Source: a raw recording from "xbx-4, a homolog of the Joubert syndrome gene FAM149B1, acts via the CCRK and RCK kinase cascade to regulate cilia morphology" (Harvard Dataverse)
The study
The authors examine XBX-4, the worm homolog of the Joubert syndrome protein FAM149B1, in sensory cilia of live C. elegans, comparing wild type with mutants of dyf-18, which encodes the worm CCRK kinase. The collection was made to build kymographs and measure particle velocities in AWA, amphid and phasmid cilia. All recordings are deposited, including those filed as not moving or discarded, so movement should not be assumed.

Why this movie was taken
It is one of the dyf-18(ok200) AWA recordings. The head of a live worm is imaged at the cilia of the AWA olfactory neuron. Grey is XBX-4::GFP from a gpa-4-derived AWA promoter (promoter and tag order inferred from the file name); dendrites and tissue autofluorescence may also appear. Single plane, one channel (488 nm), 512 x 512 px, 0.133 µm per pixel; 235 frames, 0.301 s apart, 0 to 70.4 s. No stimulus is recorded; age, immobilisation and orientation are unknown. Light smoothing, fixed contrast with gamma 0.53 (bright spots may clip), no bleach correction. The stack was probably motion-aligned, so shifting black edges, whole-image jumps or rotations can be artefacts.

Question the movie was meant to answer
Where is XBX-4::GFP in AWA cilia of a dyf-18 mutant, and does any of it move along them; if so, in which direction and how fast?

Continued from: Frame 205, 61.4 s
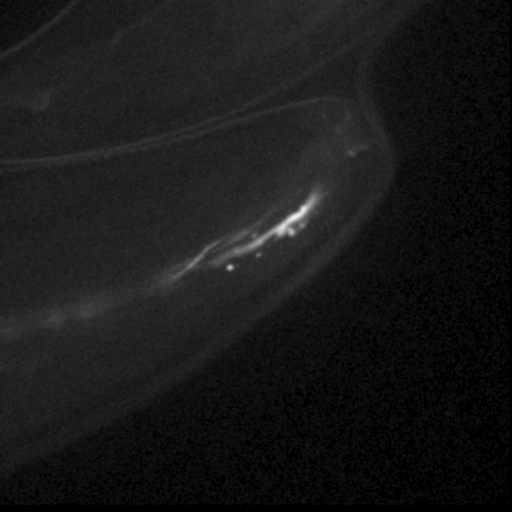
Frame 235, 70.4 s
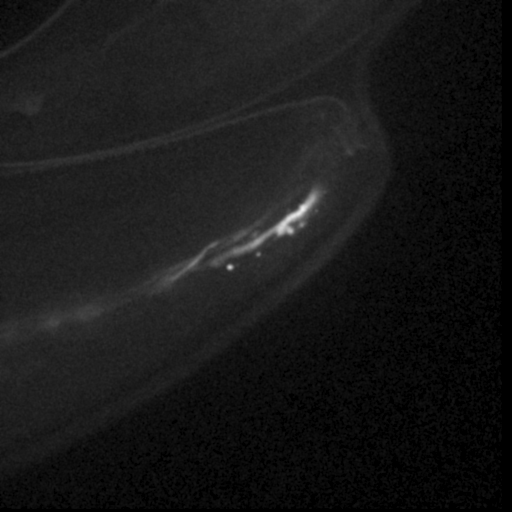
The AWA ending holds its XBX-4 in the same continuous tract from dendrite to rod through these last nine seconds. The nub inside the rod stays about 4 µm from the basal accumulation, although a train at worm IFT speeds would have covered roughly 4 to 12 µm. This strengthens the branch-point, bend or overlap reading over moving cargo; stalled material remains possible.

The nose draws back slightly and the distal rod becomes clearer, again fitting a small head movement or tilt. The side lobe now appears joined to the base, forming a short fork, so the lean at 61.4 s toward a separate vesicle looks weaker. A faint spot beside the distal rod becomes clear from about 69 s. It sits where a spot lay beside the rod through the earlier part of the movie, so a fixed vesicle or fine branch is probably returning to focus; nothing is seen leaving the rod.

XBX-4 thus ends as it began, concentrated distally without DYF-18. No particle gives a direction or speed, but weak IFT hidden by the bright pool cannot be excluded.

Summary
AWA extends a dendrite to the nose, ending in an odour-sensing cilium that depends on IFT for its proteins. In this dyf-18 mutant, XBX-4 stays concentrated at that ending throughout: a compact proximal accumulation, probably the ciliary base or a swelling beside it, a connecting stretch and a rod about 5 µm long, with weaker signal in the dendrite. A very faint loop, clearest at 49 to 50.5 s, continues from the rod's tip and bends back, probably a thin, overlong part of the cilium. The worm's head repeatedly shifts and bends, probably by muscle activity, and carries the ending with it. From 46.9 to 47.9 s the front of the head pulls back by about 2 µm and the ending pivots by about 6 degrees with little length change; most of this recovers by 50.8 s. The tract appears tapered and joined at 23.5 s, most interrupted at 35.5 s, and continuous from dendrite to rod from 57.2 to 70.4 s. The base brightens as the dendrite and connecting stretch dim, and separate puncta follow one group or the other, so tilt and focus explain these views better than XBX-4 redistribution. Bleaching probably adds a small overall dimming. The bulk pool therefore looks retained over 70 s, though exchange of individual molecules within it would be invisible.

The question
The movie answers this partly. Location is fairly clear: without DYF-18, XBX-4 still reaches the distal AWA ending and fills the probable cilium and its proximal region (0.0, 42.7 and 70.4 s). The exact boundary between base and cilium is uncertain, because no base or transition-zone marker is present and the gap between them disappears at 57.2 s. No movement is detected: once head motion is removed, no particle can be followed in dendrite, connecting stretch or rod, so no direction or speed can be given. A compact spot about a tenth to a seventh brighter than its surroundings, moving at 0.8 µm/s, would have been seen; fainter or crowded IFT would not, and clipping still limits the rod. The 46.9 to 47.9 s displacement belongs to the head. One mutant worm cannot show an effect of losing DYF-18 on XBX-4 movement.

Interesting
First, the proximal accumulation seems to sit off the dendrite's axis and forms a short fork with the side lobe (57.2 and 70.4 s). It could be a swollen periciliary membrane, a branch or neighbouring vesicles; ectopic branches do grow from the AWA periciliary membrane when IFT is lost [PMC11593760]. Confidence is moderate in the geometry and low in its identity; z-stacks with membrane, base and transition-zone markers would test it.

Second, a nub inside the rod stays about 4 µm from the accumulation from 57.2 to 70.4 s. It could be a branch point, overlap or stalled cargo. I am fairly confident it is not steadily moving; an IFT co-marker and photobleaching recovery would separate structure from stalled material.

Third, XBX-4 shows one thick rod and probably a thin looping extension, although AWA cilia are normally tree-like [PMC3965213]. A wild-type recording from the same deposit shows XBX-4 in a branched ending, and another dyf-18 recording shows a bright loop like this one. An overlong, less branched cilium folding back inside the head would explain this, as losing DYF-18 elongates cilia [PMC9391949]. Confidence is moderate that the loop is ciliary and low that branching is reduced here; compare a membrane marker in wild type, dyf-18 and rescued worms, using volumetric imaging.

